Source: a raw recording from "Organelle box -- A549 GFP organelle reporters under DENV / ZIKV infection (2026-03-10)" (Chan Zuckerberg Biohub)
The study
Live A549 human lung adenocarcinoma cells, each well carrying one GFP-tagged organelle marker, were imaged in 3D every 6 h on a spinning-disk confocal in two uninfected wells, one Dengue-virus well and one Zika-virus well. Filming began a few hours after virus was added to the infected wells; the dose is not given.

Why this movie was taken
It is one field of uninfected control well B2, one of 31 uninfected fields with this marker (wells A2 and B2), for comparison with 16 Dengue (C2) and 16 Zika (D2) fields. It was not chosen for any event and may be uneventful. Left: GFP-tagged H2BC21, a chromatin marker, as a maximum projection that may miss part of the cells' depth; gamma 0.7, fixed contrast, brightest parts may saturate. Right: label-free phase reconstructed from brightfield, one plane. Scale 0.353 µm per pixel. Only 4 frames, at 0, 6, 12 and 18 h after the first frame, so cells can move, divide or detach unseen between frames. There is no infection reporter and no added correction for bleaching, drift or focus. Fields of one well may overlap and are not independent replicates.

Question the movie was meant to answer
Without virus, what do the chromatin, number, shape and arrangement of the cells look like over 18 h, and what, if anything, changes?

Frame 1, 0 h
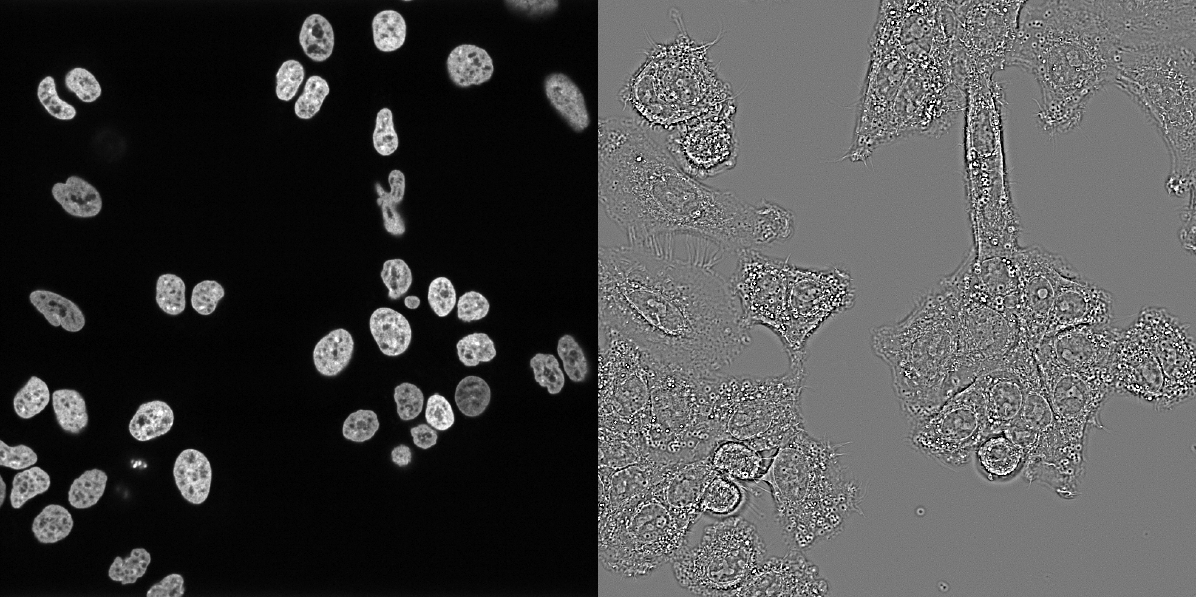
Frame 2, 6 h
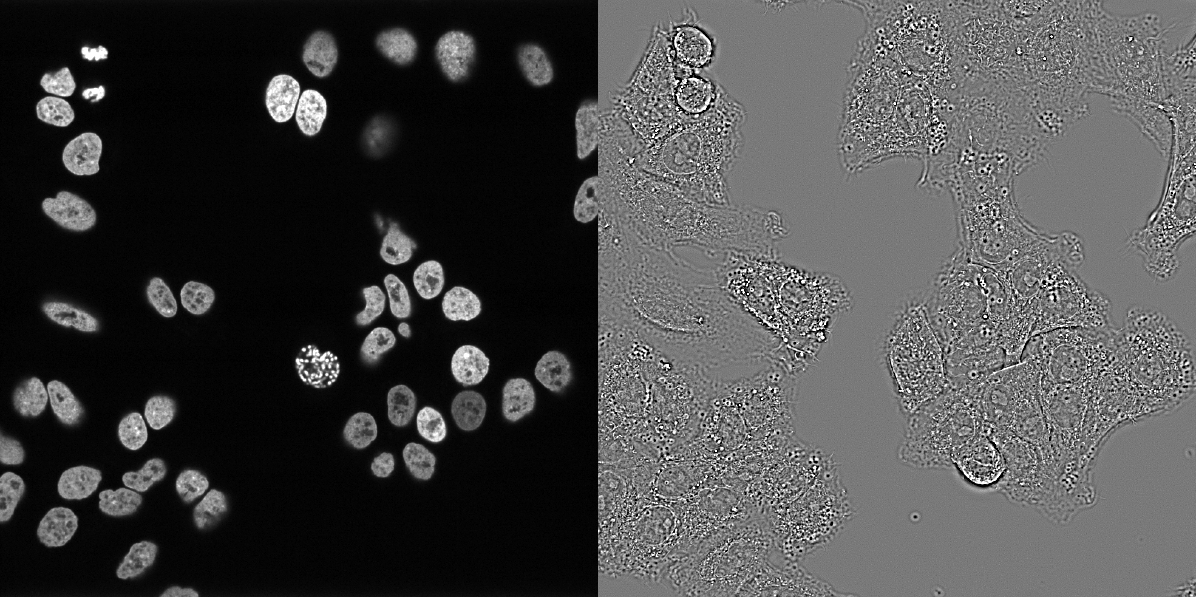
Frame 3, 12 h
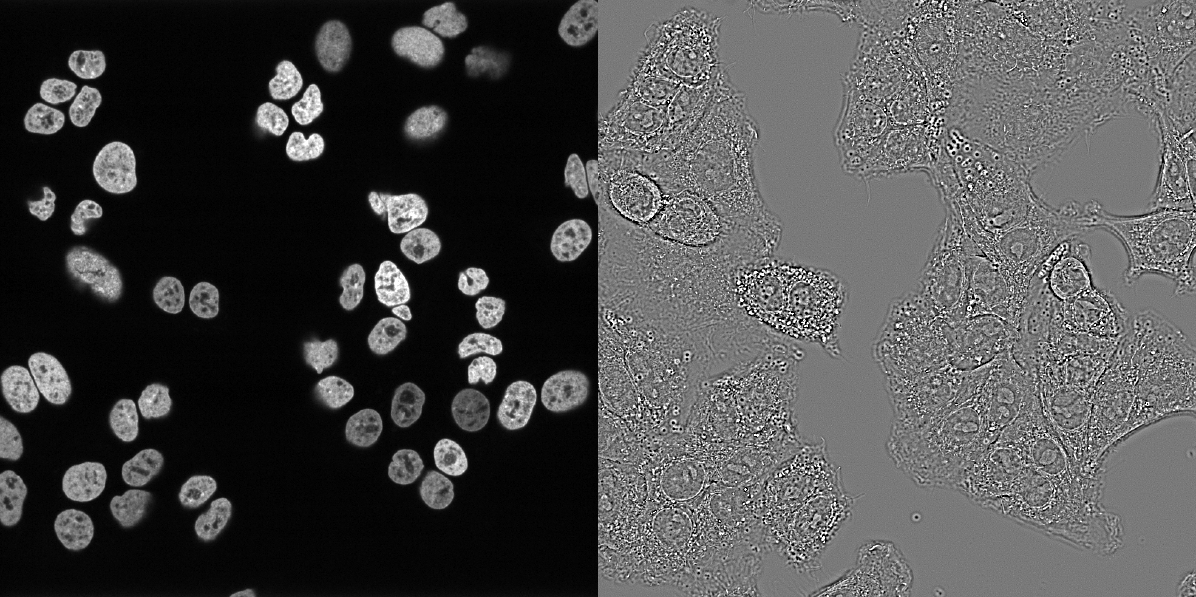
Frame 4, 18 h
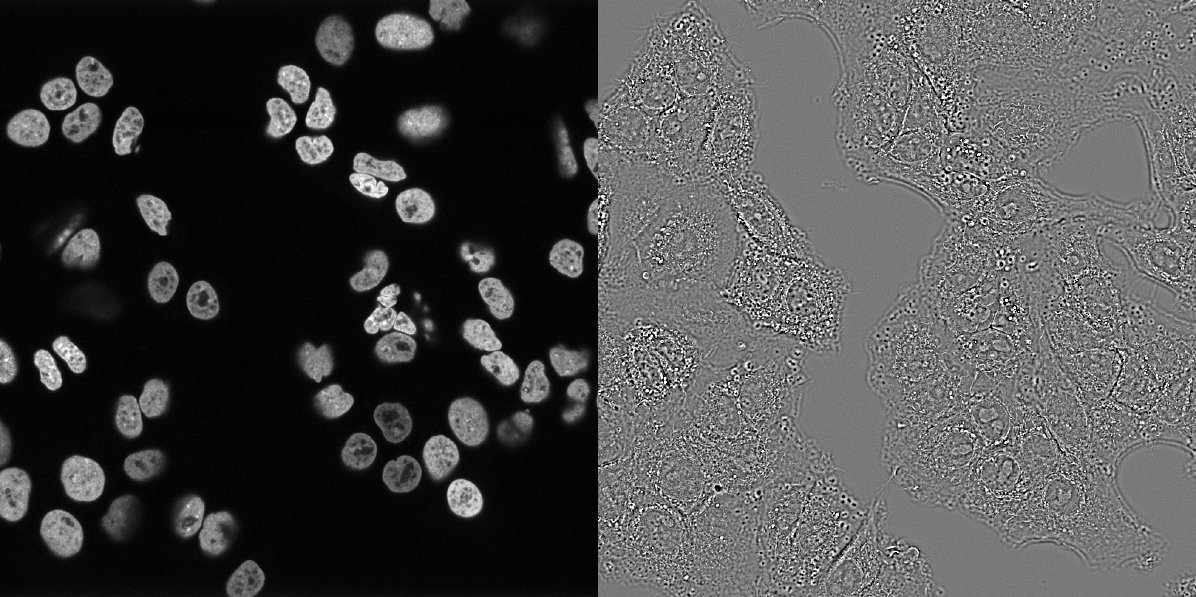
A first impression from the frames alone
Micronucleated nucleus gains H2B, then is replaced by a cluster of unequal lobed bodies. Frames: a small separate chromatin body accompanies a nucleus at 0, 6 and 12 h. The partner is larger, brighter and coarser at 12 h. At 18 h several lobes with sharp rims and dark holes lie in its place, and label-free phase suggests a cell border through the group. Established knowledge: missegregated chromosomes can form micronuclei and missegregate again. Inference: a faulty mitosis with multi-lobed nuclear reassembly, seen without virus. Division itself was not seen.

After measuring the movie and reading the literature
Micronucleated cell probably divides badly into lobed nuclei
In an uninfected lung-cancer cell culture, one nucleus with a small satellite body grows and brightens as nuclei about to divide do, and six hours later a tight group of unequal lobes plus specks lies in its place, probably the product of a faulty division that was not filmed.

The mechanism is untested: no frame shows this cell in mitosis, and no z-stack, spindle or envelope data are available. Two checks failed to support the division reading, given below.

In this uninfected field one nucleus keeps a small separate chromatin body nearby at 0, 6 and 12 h. A larger nucleus below it at 0 h is another cell, replaced by two near-equal nuclei at 6 h. The partner grows from 120 to 196 µm2 between 6 and 12 h, and its H2B signal from 372 to at least 963, with about 10% of pixels saturated. Neighbours rise only 1.09-1.19x and non-dividing nuclei dim over the movie. An upper pair grew the same way and became four nuclei. So "gains H2B" is best read as ordinary S/G2 growth (inference).

At 18 h the nucleus is replaced by a top, a middle and a triangular body, with lobes and dark holes, and four dim specks. The bodies touch in the projection, which may join or overlap separate objects.

What supports a division is the base rate. Of 20 other equally large, bright nuclei in six movies, 14 sites held two nuclei 6 h later and 2 a mitotic figure; 2 entries, one giant cell, stayed single and 2 were unclear (by eye, limits chosen after seeing this cell). The same table counts against an ordinary division: none of the 14 looks like this cluster. In one cell of another uninfected well a chromosome plate lies between a lobed nucleus with a small body and lobed nuclei with small bodies.

What does not help: total signal afterwards is 0.83 of that before, but dividing controls span 0.81-1.31 and undivided nuclei 0.84-0.94. The phase line between middle and triangular bodies resembles a nuclear rim more than the neighbouring borders. So the first reader's cell border is not supported, and one multinucleate cell is at least as likely as two daughters.

I put an abnormal mitosis at about 75%, interphase fragmentation at 14%, overlap or mis-tracking at 7%, apoptosis at 3% and artefact at 1%. That the satellite caused the error is not tested.

The record has no paper and does not report this. The biology is established: micronucleated HeLa H2B-GFP cells often form more micronuclei at the next division, and multipolar mitosis often leaves multinucleated cells; related results are in PtK1 and MCF10A. I found no A549 time-lapse of this sequence, but one cell at 6 h spacing adds little beyond a caution that lobed, micronucleated nuclei arise here without virus. The raw z-stack would settle connectivity; minute-scale imaging with tubulin and lamin would settle mechanism.

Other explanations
1. Interphase lobulation or fragmentation, about 14%. For: lobes touch at one contact; signal total equally fits; the uninfected2_15 giant nucleus, smooth at 0 h and budded at 6-18 h, though a mitosis could hide there too. Against: pre-mitotic growth just before and the 16 of 20 base rate.
2. Mis-tracking or overlap of two or more cells in depth, about 7%. For: 6 h gaps and maximum projection. Against: neighbours are accounted for.
3. Apoptosis, about 3%. For: blurred specks. Against: retained chromatin texture and holes; no rounded or blebbing cell in phase there.
4. Artefact, about 1%. Projection can make separate bodies look joined or overlapping, and clipping hides peaks, but neither makes a new group of lobes. The rise is not frame-wide; saturation underestimates it.
The specks may be new micronuclei, debris or a neighbour's fragments.

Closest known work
Nearest: PMC2851613 (opened in passages): HeLa H2B-GFP time-lapse under low hydroxyurea. Micronucleated cells entering mitosis more often gave daughters with additional micronuclei; 29/39 tripolar and 16/16 tetrapolar mitoses left multinucleated cells. Same: H2B-GFP, micronucleus, then abnormal products. Differs: mostly drug-treated HeLa with mitosis seen; it reports no relation of micronuclei to multipolar mitosis. What is left as new here is only the setting: one untreated, uninfected A549 cell.
PMC6505630 (opened in passages): PtK1 micronucleated cells commonly mis-segregate the micronuclear chromosome at the next division, sometimes with cytokinesis failure. Chromosome marked; other cell type; micronuclei from STLC washout.
PMC7502055 (opened in passages): micronucleated HeLa-H2B-GFP, with and without etoposide, form more new micronuclei per mitosis than micronucleus-free controls.
PMC13325660 (opened in passages): spontaneous, mostly tripolar, mitosis at about 1-2% in MCF10A.
PMC10307639 (opened in passages): micronuclear chromosome fragments cluster in mitosis; loosely related to the specks.
PMC4891019, PMC2464777 (opened in passages): multipolar division and multinucleation in asbestos-treated RPE-1 and lung-cancer cells, not A549.
PMC9968706, PMC6679434: abstracts only, not opened.

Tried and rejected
- Conservation of chromatin signal as evidence for division: withdrawn. 0.83 matched B's division (0.82), but other dividing controls gave 0.81-1.31 and undivided nuclei 0.84-0.94.
- Cell border between middle and triangle: profile resembles a nuclear rim, not the two neighbouring arms.
- Automated count of small bodies and low-solidity objects: touching nuclei merge and the 0 and 12 h satellites were missed; not used.
- Watershed split at 18 h leaked between triangle and lower neighbour; a check used for parts, a check for the total.
- Threshold connectivity: touching projections stay joined, so it does not show one nucleus.
- 12 h satellite area depends on method (16 µm2; 37-40 µm2 a check, box includes partner); no growth claim.
- The large nucleus below the satellite at 0 h (B, 866) is another cell: nuclei of 352 and 360 replace it at 6 h.
- Reference-class limits (size, brightness, solidity) were set after seeing A, and outcomes were read by eye.

